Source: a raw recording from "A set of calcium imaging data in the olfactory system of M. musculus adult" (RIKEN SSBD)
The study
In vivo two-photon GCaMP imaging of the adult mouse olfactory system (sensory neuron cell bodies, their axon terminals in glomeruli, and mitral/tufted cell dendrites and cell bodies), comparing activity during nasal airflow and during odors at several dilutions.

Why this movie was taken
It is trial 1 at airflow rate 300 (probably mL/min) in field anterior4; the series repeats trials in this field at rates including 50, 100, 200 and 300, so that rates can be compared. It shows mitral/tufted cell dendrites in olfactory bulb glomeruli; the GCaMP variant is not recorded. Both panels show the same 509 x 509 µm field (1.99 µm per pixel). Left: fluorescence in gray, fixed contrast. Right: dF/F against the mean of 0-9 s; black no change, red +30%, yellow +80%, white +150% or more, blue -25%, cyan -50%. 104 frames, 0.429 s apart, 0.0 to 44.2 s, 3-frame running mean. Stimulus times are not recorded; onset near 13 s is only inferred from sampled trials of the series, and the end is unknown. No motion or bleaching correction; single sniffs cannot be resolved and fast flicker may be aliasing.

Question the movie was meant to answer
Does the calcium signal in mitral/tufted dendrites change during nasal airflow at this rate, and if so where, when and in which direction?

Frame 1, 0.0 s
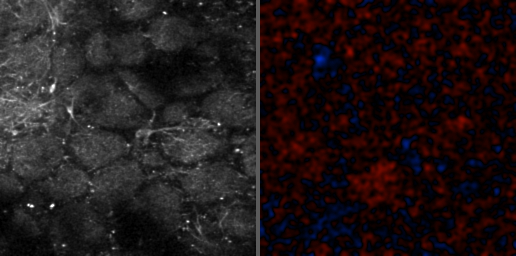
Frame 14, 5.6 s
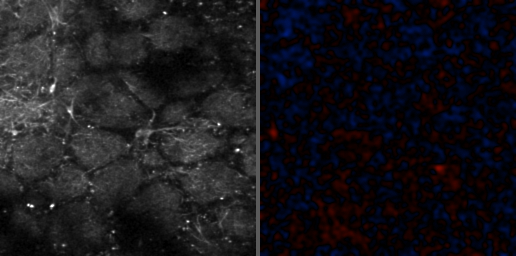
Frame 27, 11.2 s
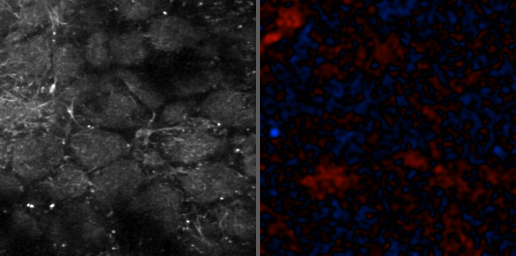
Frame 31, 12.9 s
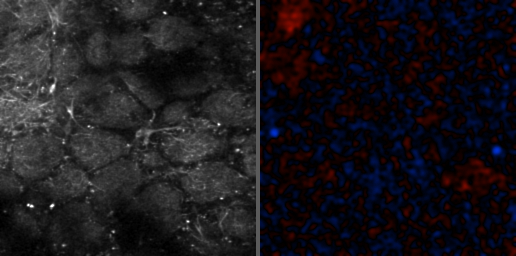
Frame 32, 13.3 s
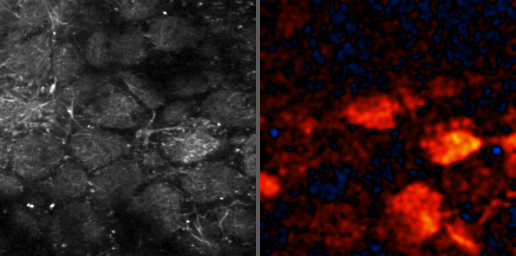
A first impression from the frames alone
Glomeruli with clear spontaneous activity tend to be the ones airflow suppresses or barely excites. Seen: the lower-right tuft, the third lower-left glomerulus, the upper-left corner and the small glomerulus beside the upper fibre bundle all rise on their own before 12.9 s. During sustained airflow each is suppressed, driven only weakly, or excited and then suppressed. The strongest airflow responders (beside the branching cell, bright upper row, left edge) show little or no clear resting activity. Established: calcium can only fall where there is tonic activity to lose, so a floor effect explains part of this, but it does not explain why spontaneously active tufts fail to be excited. Inference: clean airflow may wash ambient or self-generated odor away from receptors that were tonically driving these glomeruli, and that drive would return when flow stops. Lateral inhibition, or receptor types lacking mechanosensitivity, are alternatives. The rule is not strict: the two lowest-left glomeruli were nearly silent at rest, and the upper-row crescent rises weakly at 44.2 s.

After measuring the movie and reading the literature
Restless smell glomeruli are seldom strong airflow responders
In one patch of mouse olfactory bulb, 6 of the 8 glomeruli that flicker most at rest are hardly excited by a steady airstream, against 5 of the other 21, but flickering does not predict which are pushed below rest, and the trend fades when light from neighbours is subtracted.

The first reader proposed that spontaneously active glomeruli are those airflow suppresses or barely excites, perhaps because clean air removes odor that drove them. The evidence against comes first. Suppression is not predicted by resting activity: 2 of the 8 most restless glomeruli are suppressed, against 3 of the other 21 (p 0.60). The weaker claim, that restless glomeruli are barely excited, depends on processing: rho falls from -0.44 to -0.19 as local surround is subtracted, and from -0.62 to -0.29 as the detrending order rises. Tests needing other fields, sensory axon terminals or filtered air could not be run.

What is seen is nevertheless orderly. Nearby pixels covary at rest within compact territories: the upper-left corner, third lower-left glomerulus, lower-right tuft and several small glomeruli. Ranks repeat over six movies, and resting activity taken from other movies still predicts lower sustained responses (rho -0.40 to -0.53 at 300, -0.53 at 200), weakly at 50. Six of the 8 most restless glomeruli are excited by under 15%, against 5 of 21 others (p 0.028), and none of the 7 strongest responders is among them. These cuts were chosen after seeing the data, and all movies show the same field. Two restless glomeruli are clearly excited (+33%, +73%).

Could the data handling produce this? The 3-frame average and smoothing act on all glomeruli alike, and held-out estimates remove baseline coupling. Scattered light is the unresolved risk: surround subtraction matters only for the resting measure, where it removes contamination but also a glomerulus's own spread. It also explains why I no longer count onset transients as excitation of restless glomeruli: in 6 of 8 they are no larger than in the surround.

Causes are untested. At rate 50 the responders collapse to rest while the tuft and two lower-left glomeruli stay 17-35% down, which disfavours inhibition proportional to excited glomeruli in view. But 26 of 29 regions fall there, the tuft began bright and did not recover, and there is one such trial. Wash-out is disfavoured since suppression does not follow resting activity and fluctuations persist in flow in three of five restless glomeruli, though they fall in the other two. Reduced excitatory drive or inhibition from outside the field remain open.

The source was not available. The nearest paper opened, PMC13116878, already shows stable glomerulus-specific basal activity, little effect of clean air, and that basal activity permits decreases. What is left as new is a modest association in one field, with an untested cause.

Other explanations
1. Neuropil/scatter and low-frequency drift make the trend. For: rho -0.44 to -0.19 with surround subtraction, -0.62 to -0.29 with detrending order. Against: only subtraction from the resting measure matters, where it also removes a glomerulus's own spread (tuft 2.7 to 1.8); sharp borders. About 40%.
2. Wash-out of ambient or self-made odor. For: suppression lasts with flow and LL1, LL2 rebound. Against: suppression does not track resting activity (2 of 8 vs 3 of 21); fluctuations persist in 3 of the 5 glomeruli listed; PMC13116878 saw no significant change of basal ratios in clean air. Needs filtered versus odorous air; cannot be run. About 10%.
3. Lateral inhibition. At 50 responders fall from 209% to 5% then -7%, while tuft (-32, -35), LL3 (-23, -17) and LL1 (-32, -29) stay low, so inhibition proportional to excited glomeruli in this field is disfavoured. But 26 of 29 ROIs fall below -3% at 50 (median -9%), which could be a general decline; the tuft began bright and did not recover; one trial. Inhibition from outside the field, interneurons or saturated inhibition remain open. Any inhibition as cause of suppression about 35%.
4. Reduced excitatory drive (receptor-level inhibition, adaptation, loss of external tufted drive). Fits suppression outlasting responders; PMC8059884 ties M/T suppression to reduced glutamate. Untested here. About 35%.
5. Floor effect: concerns only suppression; does not explain weaker excitation.
Rivals 2-4 concern suppression, 1 the association, so percentages do not sum to one.

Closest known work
PMC13116878 (opened), the nearest: stable glomerulus-specific basal activity map in awake mice, sustained by endogenous OSN firing, airflow, cholinergic input and slightly by ambient odor. Same: resting activity differs stably between glomeruli; basal activity permits decreases. Differs: tonic calcium ratio across cell types; passages read do not relate basal activity to airflow response. Left as new: only the negative association of resting fluctuation with sustained airflow excitation.
PMC8059884 (opened): odor-evoked M/T calcium suppression nearly always accompanied by reduced glutamate. Differs: no airflow or resting-variance comparison in passages read.
PMC11908152 (abstract only): divisive interglomerular inhibition, odor responses.
PMC3027679 (abstract only): nasal flow rate reshapes bulbar odor response in rats.
Economo 2016, Connelly 2015 and Inagaki 2020 were seen as citations only.

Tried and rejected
Rejected: baseline coupling (held-out resting activity gives -0.40 to -0.53 at 300); brightness (rho -0.08 with response); dim ROIs (22 brighter ROIs give -0.47, p 0.027); motion. My own earlier claim withdrawn: that onset transients refute 'fails to be excited'. Peaks are +20 to +115% in the named restless glomeruli, but in 6 of the 8 most restless the onset rise is no larger than in the surround (e.g. tuft 12 vs 27, LL3 29 vs 54, bundle-side 101 vs 135; only smallBelow 90 vs 73 and r208 291 vs 212 exceed it), so spill-over may explain it. No relation within not-excited glomeruli (rho 0.17, p 0.61). Raw SD map discarded: dominated by dim noisy regions. Could not be run: other fields or mice, sensory axon terminals of these glomeruli, filtered air, raw photon counts.

